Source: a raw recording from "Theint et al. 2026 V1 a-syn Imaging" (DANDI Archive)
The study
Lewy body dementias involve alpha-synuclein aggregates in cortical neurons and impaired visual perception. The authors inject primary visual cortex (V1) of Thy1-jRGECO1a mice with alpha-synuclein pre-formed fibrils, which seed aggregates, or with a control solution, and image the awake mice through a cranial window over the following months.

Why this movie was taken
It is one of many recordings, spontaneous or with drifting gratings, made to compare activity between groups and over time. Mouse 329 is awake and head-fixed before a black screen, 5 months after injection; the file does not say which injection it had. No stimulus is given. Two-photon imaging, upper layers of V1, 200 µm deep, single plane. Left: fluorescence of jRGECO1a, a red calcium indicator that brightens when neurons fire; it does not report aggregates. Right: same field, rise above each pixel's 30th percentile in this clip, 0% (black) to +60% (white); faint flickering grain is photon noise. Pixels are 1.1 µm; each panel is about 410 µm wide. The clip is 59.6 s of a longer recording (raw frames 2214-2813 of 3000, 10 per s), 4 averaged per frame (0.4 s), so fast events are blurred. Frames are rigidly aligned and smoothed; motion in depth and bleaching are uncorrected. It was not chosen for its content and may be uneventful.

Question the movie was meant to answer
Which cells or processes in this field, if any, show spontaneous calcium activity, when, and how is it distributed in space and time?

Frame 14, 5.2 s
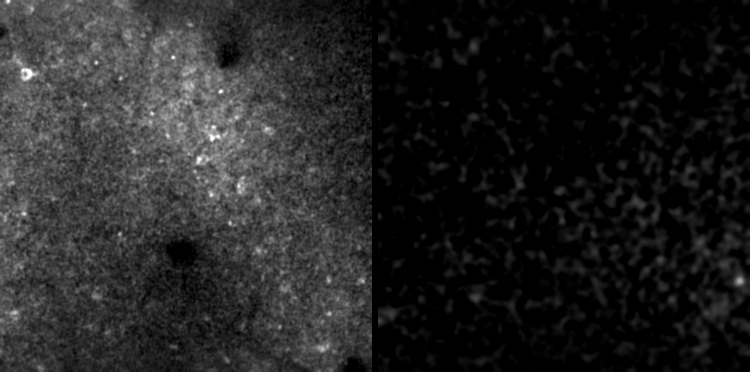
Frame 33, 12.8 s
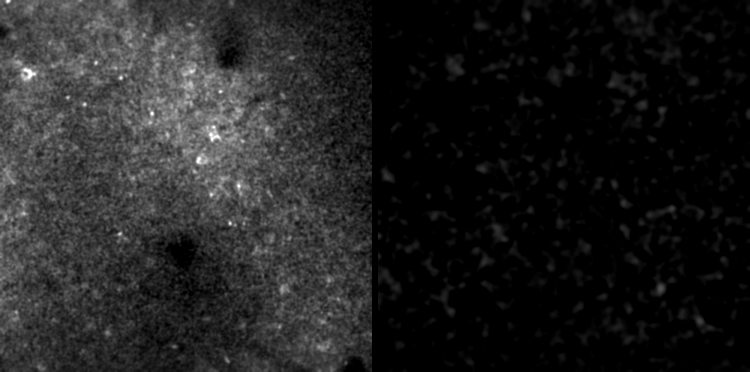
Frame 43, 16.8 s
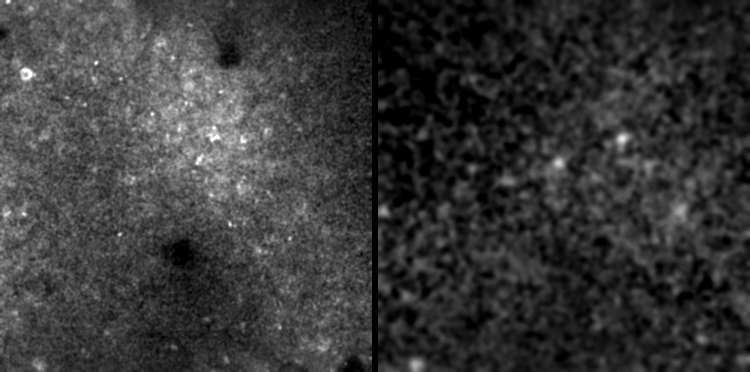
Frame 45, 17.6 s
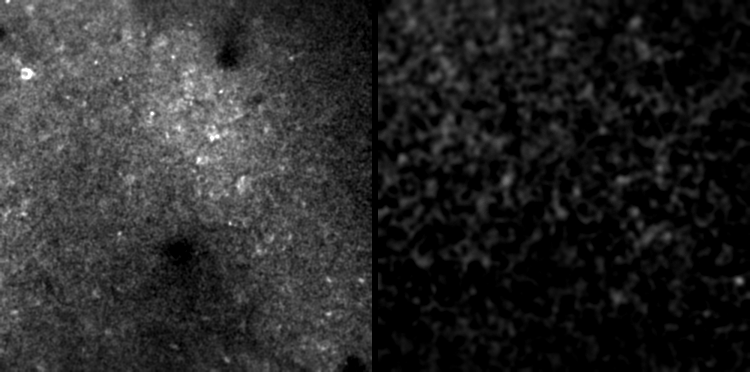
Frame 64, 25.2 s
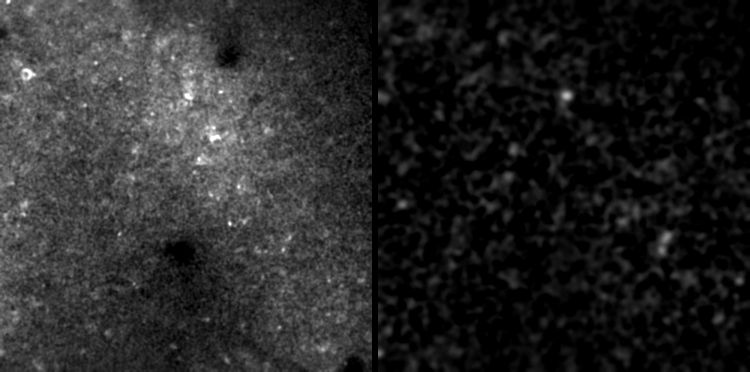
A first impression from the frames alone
One edge site lights repeatedly, almost always while the surrounding neuropil is dim. Seen: a spot at one fixed position rises at 4.8-5.2, 10.0, 13.6, 17.6, 25.2, 28.8, 30.4, 34.0 and 47.6 s. The notes treated several of these as unrelated edge sources. It is not evident in the diffuse-rise frames 3.6, 16.8, 27.2, 33.6, 40.0, 42.4, 52.0 or 56.0 s. Most active frames are lulls or frames where this side is dim. It is also absent in the lows at 12.8, 28.0 and 42.8 s, so being in a lull does not by itself make it appear. Inference: this may be a neuron or process whose firing is opposed to the shared drive, for example one released when local excitation or inhibition withdraws. Alternatives are an object entering the plane with small depth shifts, edge effects of alignment, and low contrast hiding weak events against bright neuropil.

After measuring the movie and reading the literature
Edge spot fires with distant cells, not neighbours
In one minute of recording from an awake mouse's visual cortex, one small spot lit up 15 times, 12 of them within 0.4 s of one of two active spots almost 0.4 mm away, and it tended to miss the moments when the tissue around it was brightest; why is untested.

First, what could not be tested: the raw 10 Hz trace, the other 2400 frames, axial motion, behaviour and cell identity. Everything below is one site in one 60 s clip.

The spot at the right edge is a real, repeatedly active fluorescent profile, most likely neuronal given the indicator. It is about 9 x 6 um, stays in place, and is independent of residual local shift and of the bright profile beside it. It produced 15 transients in the first 48 s and none in the last 11 s. The first reader missed six because those moments were not among the stills.

'Almost always' in dim neuropil is too strong. Peaks average the 31st percentile of local neuropil (p = 0.014) but range from the 5th to the 66th. The brightest fifth of frames is avoided (2 of 32 active), while the two dimmest fifths are used alike (10/29, 13/30). Against a negative relation, raw brightness is uncorrelated with neuropil (-0.06), the residual is not significant in the first 48 s (-0.12, p 0.13), and the largest events show no significant bias. Across five movies only 2 of 224 sites show such a bias, fewer than chance. So there is no evidence for a class of cells opposed to local drive. Release by a preceding dip also fails: neuropil is not low one frame earlier.

What holds better is whom the spot fires with. Twelve of 15 events fall within 0.4 s of an event at one of two sites about 380-390 um away. Each partner alone exceeds chance (11 of 15 against 5.3; 8 of 15 against 3.5; p = 0.007), still in the first 48 s (p = 0.026 each). The strongest correlation, 0.51, survives correction over 41 distant sites (p = 0.007) and is the highest best-partner value of 42 sites. Its neuropil shows the same: upper-left minus lower-right contrast is above median at 12 of 15 peaks, with active sites masked and static gain regressed out. Three of 9 right-side sites share this contrast; one clearly opposes it. Two other correlated sites do not coincide convincingly (4 of 15, p 0.23; 8 of 15, p 0.10).

Stray light and laser gain are unlikely, because vessel lumens stay nearly flat. The contrast does follow static gain weakly (-0.33), so a small optical part remains. The loosely linked corner is absent in 3 of 4 other movies.

My reading is that this profile fires with a distant small group rather than with its surroundings. Soloists and spontaneous ensembles are established in mouse V1 (PMC6557841; PMC8376248). The mechanism is untested, and the source paper could not be opened. Ordinary biology, modest lead.

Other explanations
1. Ordinary independent site, dim-neuropil bias picked from many: about 25%. For: most extreme of 42 here, 2 of 224 overall, fewer than chance; raw rho -0.06. Against: cross-field coactivity survives correction over 41 sites.
2. True opposition, release by local withdrawal: about 5%. For: neuropil low at the peak frame. Against: not low one frame before (54th percentile, p 0.69) nor clearly after (44th, p 0.20); silent in the lulls at 12.8, 28.0, 42.8 s. A sub-0.4 s lead cannot be tested after 4-frame averaging.
3. Depth or lateral motion: about 3%. Against: unrelated to local residual shift (0.01, -0.05, 0.07), to the bright neighbour 32 px away (-0.03) and to static gain (-0.05). For: weak relations with global dy (0.18, p 0.026) and template match (0.20); the regional contrast itself follows static gain (-0.33, -0.17), though regressing that out leaves the result. Axial motion has no direct measure.
4. Laser flicker or stray light: under 2%. Vessel lumens show slopes of only 0.04, 0.27 and 0.04; static gain does not follow global brightness.
5. Alignment edge artefact: under 1%. Fixed and spot-shaped, inside the trimmed field.
6. State change at 48 s: not decidable. Four of 16 busy sites stop, while the summed rate falls only from 6.5 to 4.9 per s; no behaviour record.

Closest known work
Nearest: PMC6557841 (opened in passages): two-photon spontaneous activity in mouse V1 L2/3. Same: a continuous range from weakly coupled soloists to choristers, and active but network-uncoupled SST cells; correlation falls with distance. Differs: identified cells, many cells; relation to local neuropil was not among the passages read. Left as new: one site whose strongest partners are about 380-390 um away while it avoids its own bright neuropil; a single case.
PMC8376248 (opened in passages): spontaneous ensembles in awake mouse V1 L2/3. Same: coactive groups. Differs: relation to local neuropil not seen in the passages read.
PMC13171287 (opened in passages): macaque V1/V4, soloists weakly follow ON-OFF states, citing Okun 2015. Differs: species, spikes.
PMC5519560 (opened in passages): mouse V1 neuropil correlated to at least 200 um; neuropil correction matters. Here opposite corners correlate at only 0.37.
PMC7224697 (opened in passages): population coupling and plasticity, model plus Allen data.
PMC8643497 (opened in passages): fibril-seeded mice, S1, raised activity and synchrony; group effect.
PMC4449271 (Okun 2015): tried, not in the collection. PMC5030095: abstract only.

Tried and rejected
Processing: display clipping negligible (0.0015% black annulus pixels). The right panel's 30th-percentile baseline was not used; traces come from the left panel. Rigid alignment cannot create a local spot; 4-frame averaging hides sub-0.4 s order and makes coincidence coarse; the 60 s excerpt is a fifth of the recording and includes one long silence, so first-48 s tests are given. Stills: 27% active against 26% of all frames, global brightness nearly even, so they did not create the bias, though they hid six events. Detectability, motion, laser gain: checks. Preceding dip: none at one frame. Lag relation with local neuropil: small and inconsistent. Same site in other mouse-329 clips: different field. Late state: brightness and variability of the last 11 s not exceptional (80th, 20th percentile). Could not be run: raw 10 Hz trace, other 2400 frames, axial motion, behaviour.

